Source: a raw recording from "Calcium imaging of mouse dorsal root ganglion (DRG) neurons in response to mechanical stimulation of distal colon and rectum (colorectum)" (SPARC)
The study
The authors image whole DRGs, ex vivo and still connected to the colorectum, to characterise how colorectal sensory neurons respond to mechanical and chemical stimuli and where they lie in the thoracolumbar and lumbosacral ganglia.

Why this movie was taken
It is one of many routine recordings across mice, ganglia and stimuli, not chosen for what it shows. L2 DRG, male, 25.8 weeks, saline group. Stimulus, read from the file name: mucosal shear (fluid flow along the lining; 20-30 ml/min in the record); onset times not recorded. VGLUT2 sensory neurons express GCaMP6f (brighter when calcium rises); widefield. Only a small share of the neurons serve the colon. Top: fluorescence as deposited, reduced in size. Bottom: same field, aligned, each spot's rise over its baseline relative to its surroundings (black none, white 4%), lightly smoothed; it hides field-wide changes, and movement, focus shifts or debris can light it up; rings or crescents are probably dust. 175 frames, 0 to 34.8 s, one in 12 of 2100 kept, so brief events can be missed. Scale not recorded.

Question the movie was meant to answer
Do any neurons in this ganglion change calcium during mucosal shear, and if so which, when and for how long?

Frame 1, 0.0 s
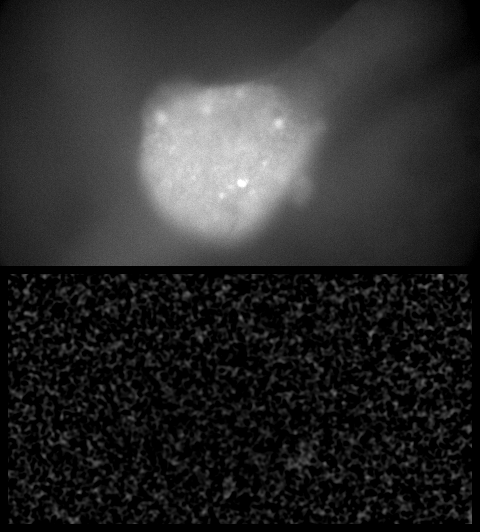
The L2 dorsal root ganglion holds the cell bodies of sensory neurons, each of which sends one axon branch to the periphery and another toward the spinal cord. Here the ganglion is a compact, glowing mass, with a dimmer band leaving one flank that is probably its nerve or root. Most of these neurons serve skin, muscle or other organs; a small minority reach the colorectum, in L2 mainly through the splanchnic nerves. When fluid shears the mucosa, mechanosensitive endings there could fire. Spikes that invade the soma open voltage-gated calcium channels, and GCaMP6f brightens within tens to hundreds of milliseconds, then fades over roughly a second or more as calcium is cleared. The experiment asks which somata, if any, do this.

For now the ganglion shows no convincing response. A few bodies stand out from the diffuse glow: rounded ones near the upper margin that are probably somata, and small, sharp ones in the lower half that could be small neurons, autofluorescent pigment or debris. The rise map is flat at their positions, so their brightness is a standing level: high indicator expression, raised resting calcium in a stressed cell, or simply a superficial position. The only faint rise, over the small lobe on the ganglion's edge, is broad and cell-unlike, more probably slight movement or focus change than firing. Whether shear has begun is unknown.

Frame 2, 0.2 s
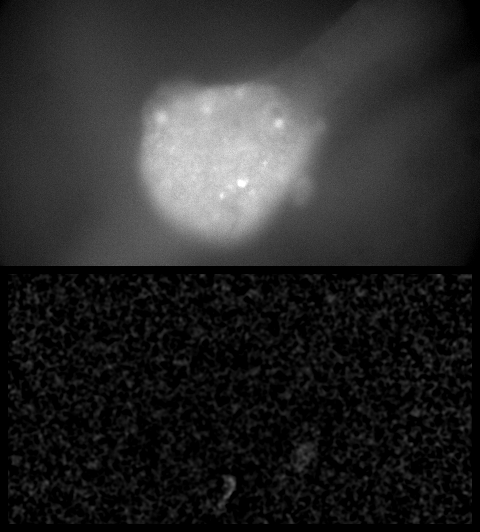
No soma in the ganglion shows a convincing calcium rise over this fifth of a second. GCaMP6f would have had time to begin brightening if a neuron had fired a burst, yet the standing bright bodies, including the brightest, stay flat on the rise map. Their steady glow still says nothing about shear.

Two places are slightly raised. A thin curved streak is now plain near the ganglion's lower margin. The tissue there was already about as bright a moment earlier, so this is a standing difference and not an onset, and a neuron filling with calcium should light up as a rounded body; the crescent is more likely dust or a crease against the tissue. The broad faint patch persists on the small edge lobe. The lobe could hold out-of-focus cells, but with no cell outline or clear onset, slight movement or a slow baseline difference is at least as likely as firing.

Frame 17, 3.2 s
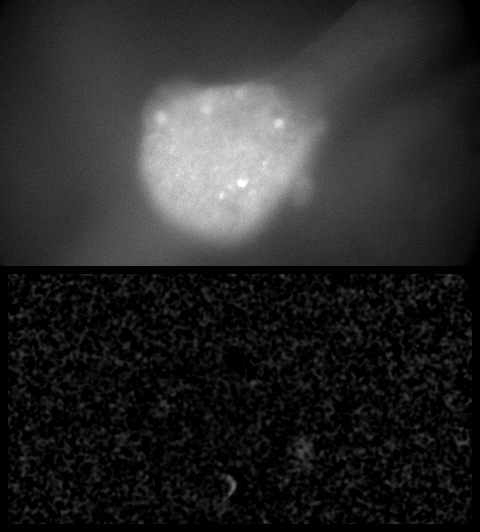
The ganglion stays quiet for these three seconds: no soma shows a calcium rise that stands clear of the flicker, and the standing bright cells keep their glow without rising over baseline. This fits what is known of DRG somata, which are mostly silent unless their endings are driven. Either shear has not begun, or no colonic neuron in view is firing strongly enough. A single spike in a deep cell could still be lost in the widefield haze.

The small edge lobe keeps its faint, ragged lift, wavering slightly but neither climbing nor fading. After a brief burst, GCaMP6f should have largely decayed by now. Steady firing could hold a plateau, but the lift was there from the start and shows no cell outline, so a baseline offset or slight focus difference is more likely. The crescent near the lower margin also stays put, changing only its shape, which further supports dust over a neuron.

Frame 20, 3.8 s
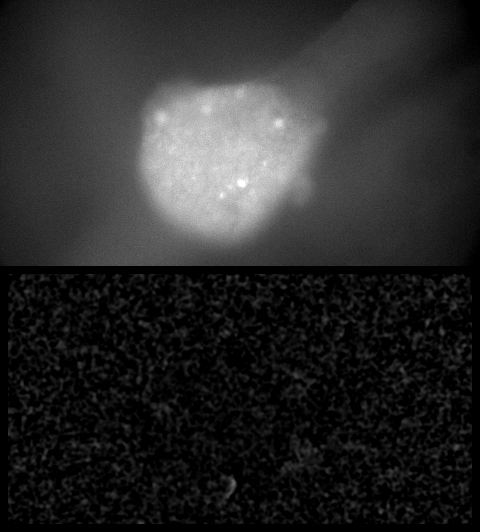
The ganglion's neurons still show no calcium response: none of the standing bright somata rises above its baseline in this 0.6 s, and no new rounded body lights up. A colonic afferent firing a burst would be expected to brighten as a compact cell body, so any shear-driven activity here is either absent or too weak to detect through the haze.

What shifts is confined to the ganglion's flank. The lift on the small edge lobe loosens and fades slightly, spreading along the adjoining margin, while a very faint, ragged patch appears by 3.6 s farther up the same side, near the bright soma there. Neither has a cell outline, and both are scarcely above the flicker. Their shared place along the tissue edge favors slight movement or refocusing over two neurons firing. Because the ganglion is still tethered to the gut, flow or contraction in the colon could tug on it, but that is a guess, and it does not date the onset of shear.

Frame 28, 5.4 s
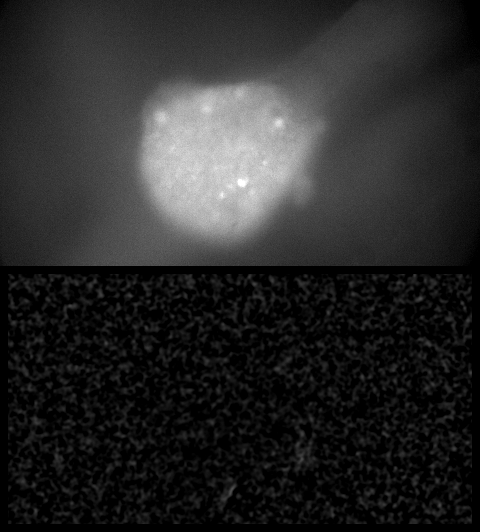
The ganglion is jolted at about 4.6 s, probably as fluid starts to flow through the gut it is still tethered to, yet no neuron answers with calcium. The whole ganglion shifts abruptly by about a fiftieth of a soma's width, and its glow dims by about 1%, the surrounding tissue by up to 3%. Firing neurons would brighten as separate somata, so this is tissue and light moving, not calcium. The link to flow is an inference: in a companion shear recording of this ganglion a like jolt comes at 4.4 s, and in its distension recordings such jolts bracket four five-second steps, as the published pressure protocol would give (PMC6513768). The standing bright bodies do not rise and no new cell body lights up in the second after the jolt.

The ragged patch near the bright soma on the flank had gone by 4.4 s, too faint and shapeless to count as a transient. The edge lobe's lift gathers between 4.4 and 4.8 s, then loosens, while the crescent near the lower margin thickens into a hook and shrinks to a thin streak. Their changing together with the jolt shows that movement shapes these signals.

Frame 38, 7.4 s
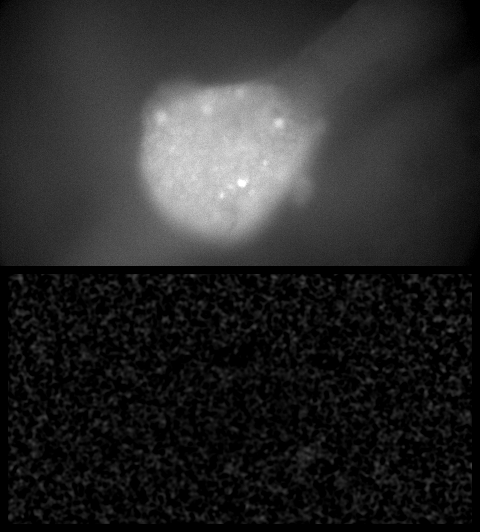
The ganglion's neurons stay silent at the soma for another two seconds, probably with shear now running: no new cell body fills with calcium, and no standing bright body rises clearly. One rounded body near the upper margin, at the end farthest from the nerve, wavers up by about 0.4% around 6 s and is back by about 7 s. That is hardly larger than the strongest flicker elsewhere in the ganglion and far below an ordinary response, so it cannot be counted as firing. A sustained burst from a shear-sensitive colonic afferent should have built up a visible, rounded GCaMP6f signal, so any such firing in view is absent, sparse or too deep to resolve.

The crescent near the lower margin fades in the wake of the jolt at 4.6 s, returns faintly at 6.4 s and is lost in the flicker by 7.4 s. In a distension recording of this ganglion a streak at the same place also fades after the first jolt, so it depends on how the tissue sits: dust, or perhaps a small vessel or crease. The edge lobe's weak lift persists without a cell outline. That it outlasts the crescent means the two need not share one cause, but a baseline or focus offset still explains the lobe better than firing.

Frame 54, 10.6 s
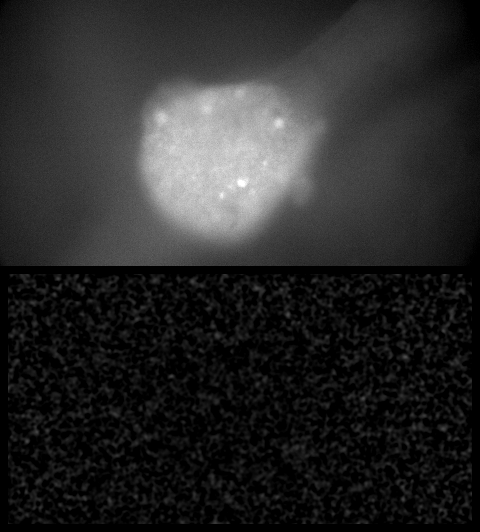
The ganglion's neurons give no detectable transient over these three seconds, although shear has probably been running since about 4.6 s: no standing bright body rises clear of the flicker and no new cell body lights up. Such silence is not surprising in L2. In other mouse recordings, mucosal afferents make up about 4% of mechanosensitive splanchnic fibres against 25% in the pelvic nerve, and muscular-mucosal afferents are found only in the pelvic supply. Most mechanosensitive splanchnic endings are mesenteric or high-threshold vascular ("serosal") ones, which gentle flow may not reach (PMC6288476).

The edge lobe's weak lift tightens slightly at 8.4 s, then slackens and by 10.6 s is barely above the flicker. It has no sharp onset or cell outline, so this slow waning fits a drifting baseline or focus better than the end of a burst, and meanwhile the whole ganglion creeps slowly back from where the jolt left it. The crescent near the lower margin has not returned, which also argues against any sustained firing there.

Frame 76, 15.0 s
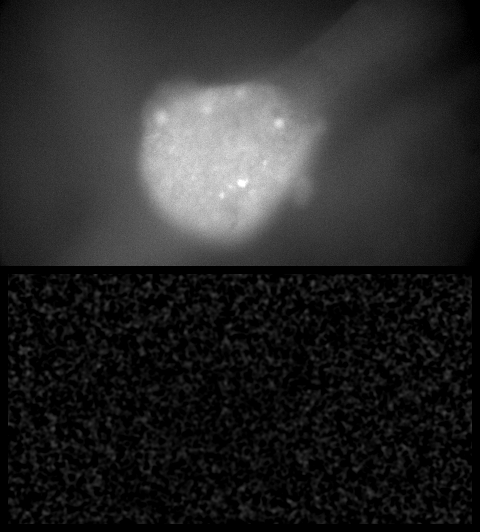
One neuron near the ganglion's upper margin is slowly parting from its neighbours, though nothing here looks like a spike-driven transient. Over the first fifteen seconds this dim, rounded soma gains about 1% relative to the tissue around it, mainly by keeping its glow while the rest of the ganglion fades, and the change is too gradual to stand out yet on the rise map. GCaMP6f filling with calcium after a burst should step up within a fraction of a second. A creep spread over many seconds suits slow focus drift or uneven bleaching better, though slowly mounting low-rate firing is not excluded. The creep was probably already under way before the jolt at 4.6 s, which argues against shear as its cause. The other standing bright bodies show no transient and no new rounded body lights up.

The edge lobe's weak lift sinks into the flicker by 12 to 14 s and shows only a faint, brief trace near 15.0 s, although the lobe itself glows much as before. Its disappearance over many seconds, far slower than GCaMP6f's usual decay after a burst, supports drift, though gradually waning firing in out-of-focus cells cannot be strictly excluded.

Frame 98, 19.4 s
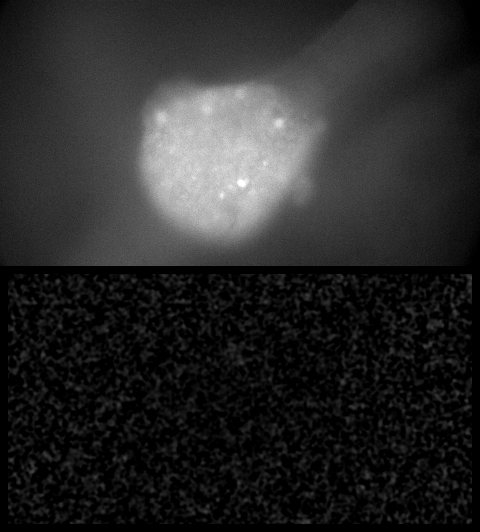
The neuron near the ganglion's upper margin keeps separating from its neighbours from 15.0 to 19.4 s, and its lift now begins to show on the rise map as a weak, loose patch over the soma, clearest at 19.4 s. It has gained about 1.5% since the start, at the same slow pace as before, with no step that would mark a burst. Spikes invading the soma would add abrupt rises that decay over a second or so, so steady drift remains the simpler reading. No other cell body gives a transient, and neither the edge lobe nor the crescent site lifts again. A transient of about 3% in a superficial soma should have stood out; a smaller, briefer or deep one could still be missed.

The other standing bright bodies have now held their glow for over 19 s without a clear transient. Repeated bursting would probably have made them fluctuate, so steady indicator level or chronically raised calcium remains likelier. Shear is probably still running, since the ganglion has not jumped back from its shift at 4.6 s, so the quiet is meaningful though not conclusive.

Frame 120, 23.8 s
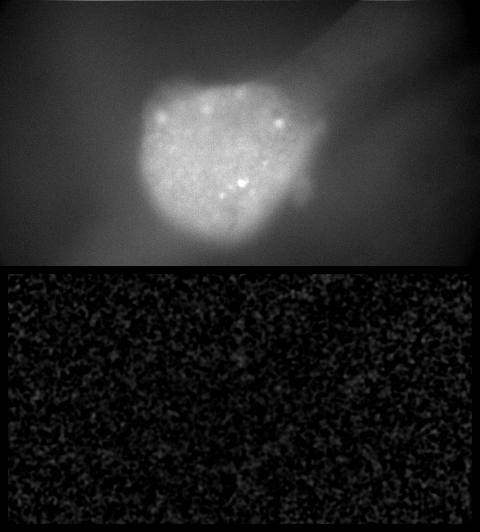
The neuron near the ganglion's upper margin now shows a lift that matches a cell body and not an edge or crescent, but it is the continuation of a slow climb and not a new response. The lift sits over the dim, rounded glow closest to that margin, weak at 20.2 s, clearer at 20.8 s and still discernible at 23.8 s. Relative to its neighbours the soma has gained nearly 2% since the start, without a step or a decay.

Persistence in one place argues against random noise, and low-rate firing could hold GCaMP6f raised. Yet in a distension recording of this same ganglion at this focus, the same soma climbs by a similar amount over the same half minute, and at another focus during shear it barely changes. A rise that follows the recording and the focus and not the stimulus is more likely slow focus drift or uneven bleaching than firing evoked by shear. A bright, rounded body on the nerve-side flank also creeps up, by well under 1%, so slow local change is not confined to one cell. The remaining bright bodies stay flat.

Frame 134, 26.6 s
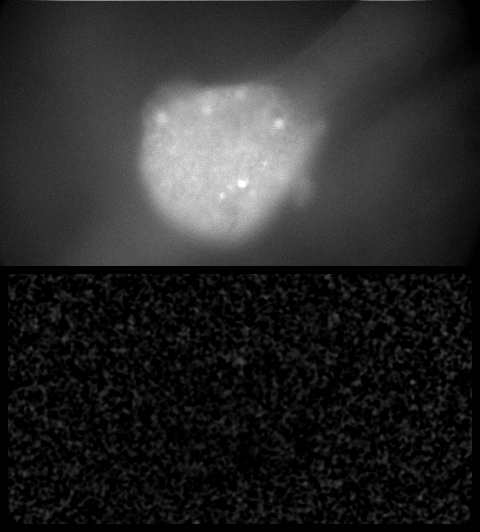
The ganglion is jolted a second time at 26.6 s, probably because flow through the gut has stopped, and again no neuron answers with a transient. The tissue jogs opposite to its shift at 4.6 s, and the whole field brightens by about 2% at once, the surroundings by up to 5% and the ganglion by only 1.5%. A gain larger outside the ganglion than within it cannot be GCaMP6f in somata; it reflects movement and light. A companion shear recording of this ganglion shows the same pair of jolts, at 4.4 and 26.4 s, so shear probably ran for about 22 s here, although nothing in the movie records the flow itself.

The neuron near the upper margin keeps its slow lift through the end of this period. It is centred on the same dim, rounded glow, a little clearer at 24.2 and 26.2 s and weaker at 25.2 and 26.6 s, wavers no larger than the flicker. Its gain over its neighbours since the start is about 2%, reached so gradually that slow refocusing of one blurred soma remains likelier than continued firing. The other bright bodies show no transient and the edge lobe does not lift, so no group of neurons is recruited.

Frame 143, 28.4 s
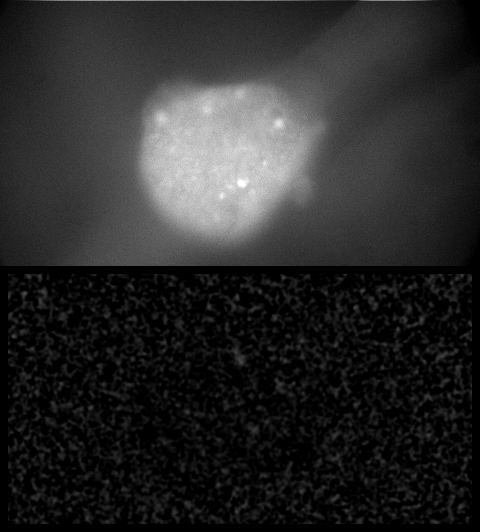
The neuron near the ganglion's upper margin keeps its raised glow after shear has probably stopped, which is evidence against shear-driven firing. If flow had been sustaining its spikes, GCaMP6f should begin to fade within a second or two of the jolt at 26.6 s; instead the soma stays about 2% above its starting level relative to its neighbours. An afterdischarge or slow calcium clearance could prolong a real signal, but slow drift needs neither.

The ganglion is settling in its new position, and the outlines of weak signals change with it. Around 27.8 s the lift stretches into a short slanting arc, then is somewhat more compact by 28.4 s; a small shift of a blurred cell or flicker could do this. Over the same moments a thin oblique streak returns at the old crescent site near the lower margin, strongest at 27.8 s and gone by 28.4 s. It faded after the first jolt and flares briefly after the second, which marks it as something seen through moving tissue and not a neuron. The bright body on the flank dips by a few tenths of a percent at the jolt and recovers, probably for the same reason. No other cell body joins in.

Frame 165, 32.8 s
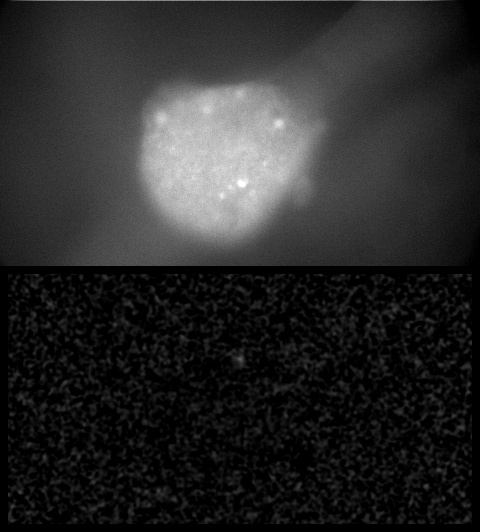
The neuron near the ganglion's upper margin remains raised through 32.8 s, some six seconds after shear probably ended. The lift stays on the same dim, rounded glow in every sampled moment, mostly compact, and has flattened out a little above 2% over its neighbours. GCaMP6f should have fallen back within this time if flow-driven spikes had been holding it up. Ongoing firing unrelated to flow could sustain such a plateau, as could slow calcium clearance in a stressed cell. But the signal built up over about twenty-five seconds without discrete steps and has not decayed, and the same soma climbs alike in a distension recording, so slow drift or uneven bleaching is the likeliest explanation.

The other bright bodies give no transient, the edge lobe shows no lift and the crescent site stays near flicker level. Neither the start nor the probable end of flow has drawn out a cell-sized response, so a shear response cannot be claimed.

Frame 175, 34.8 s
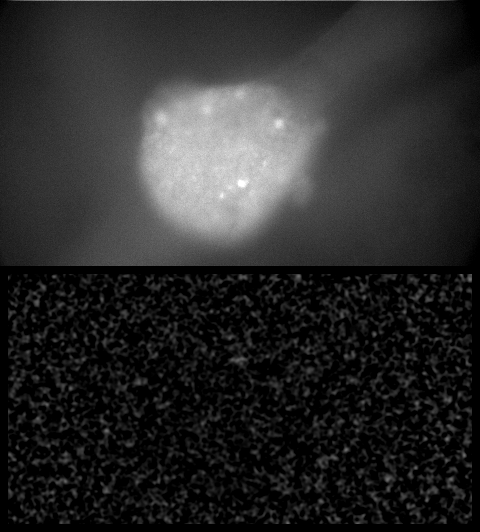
The neuron near the ganglion's upper margin keeps its raised glow to the end of the recording, eight seconds after shear probably stopped. The lift stays on the same dim soma, weaker at 33.8 s and compact again by 34.4 s. Its flattening at 34.8 s coincides with stronger flicker across the whole field, so it says nothing about the cell. With a slow, stepless build-up and no return to baseline, drift or uneven bleaching is likelier than firing, which still cannot be excluded.

The edge lobe now looks darker than its surroundings on the rise map, having slipped below its baseline. It has lost over 1% against its surroundings in half a minute, a slow change opposite to the soma's, which shows that drift affects local structures here; it fades in the distension recording too.

No other cell body responds. The recording therefore offers one slow, sustained change that does not follow the probable start or end of flow, and no clear shear response. Because small or deep signals could be hidden, and a ganglion holds few colonic neurons, it does not show that L2 neurons are insensitive to shear.

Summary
The L2 ganglion houses sensory cell bodies whose peripheral axons serve many tissues, only a few of them colonic. If shear excites a colonic ending, spikes travelling along its axon can invade the soma, open calcium channels and brighten GCaMP6f, which should fade over a second or so after firing stops. No soma clearly did this. The ganglion was jolted at about 4.6 s and jogged the other way at 26.6 s, with brightness steps across the whole field. A companion shear recording shows the same pair of jolts, and distension recordings show jolts around each five-second step, so flow probably ran between those times. One dim soma near the upper margin gained a little over 2% on its neighbours, climbing slowly from near the start, noticeable from about 19 to 20 s, and level after about 25 s. The same soma climbs during distension, so drift or uneven bleaching is likelier than firing. The edge lobe drifted the opposite way, from slightly above to below baseline. A crescent near the lower margin faded after the first jolt and flared briefly at 27.8 s after the second, more like dust, a crease or movement than a neuron.

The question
No neuron gives a clear calcium transient during or after the probable shear period, about 4.6 to 26.6 s. The bright bodies show none at 0.0, 3.8 and 15.0 s, and the crescent at 3.8 s is not cell-shaped. The one candidate, the dim soma near the upper margin, is faintly raised at 26.6 s and still at 34.8 s. It probably began climbing before the first jolt, took no step at either jolt and did not fall after the second, so it does not behave like a shear response. The timing is inferred from tissue movement, not recorded. A soma-sized transient of about 3% should have been seen; weaker, deeper or briefer ones may have been missed, so insensitivity to shear is not shown. Scarcity would fit other mouse work, in which mucosal afferents are about 4% of mechanosensitive splanchnic fibres and 25% of pelvic ones (PMC6288476).

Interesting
1. The upper-margin soma's slow climb recurs in a distension recording at the same focus but hardly at all at another focus. Confidence that something changed locally is high; that it is firing, low. Recording with no stimulus, focus tracking, and nerve block with lidocaine or tetrodotoxin would test this.

2. The stimulus seems to write itself into the tissue as paired jolts. Confidence that the ganglion moved is high; that flow caused it, moderate to high. Logging the pump or valve alongside the camera would settle it, and would let small signals be averaged over repeated onsets.

3. Several bodies glow steadily without transients. The rounded ones may be neurons with high indicator expression or raised resting calcium; the small sharp ones could be small neurons or autofluorescent pigment such as lipofuscin. Their lack of transients is fairly certain, their identity is not. A calcium-insensitive excitation wavelength, a second emission band and a potassium challenge would separate these.

4. No clear spontaneous transients appear anywhere, although dissection can provoke ectopic firing; in living control mice one study scored about 10% of L4 neurons as spontaneously active (PMC11017743). The neurons may be healthily quiet, or poorly responsive. Confidence in the quiet is moderate, since frames were skipped and haze hides deep cells. Nerve stimulation, then high potassium, would test whether these somata can respond.

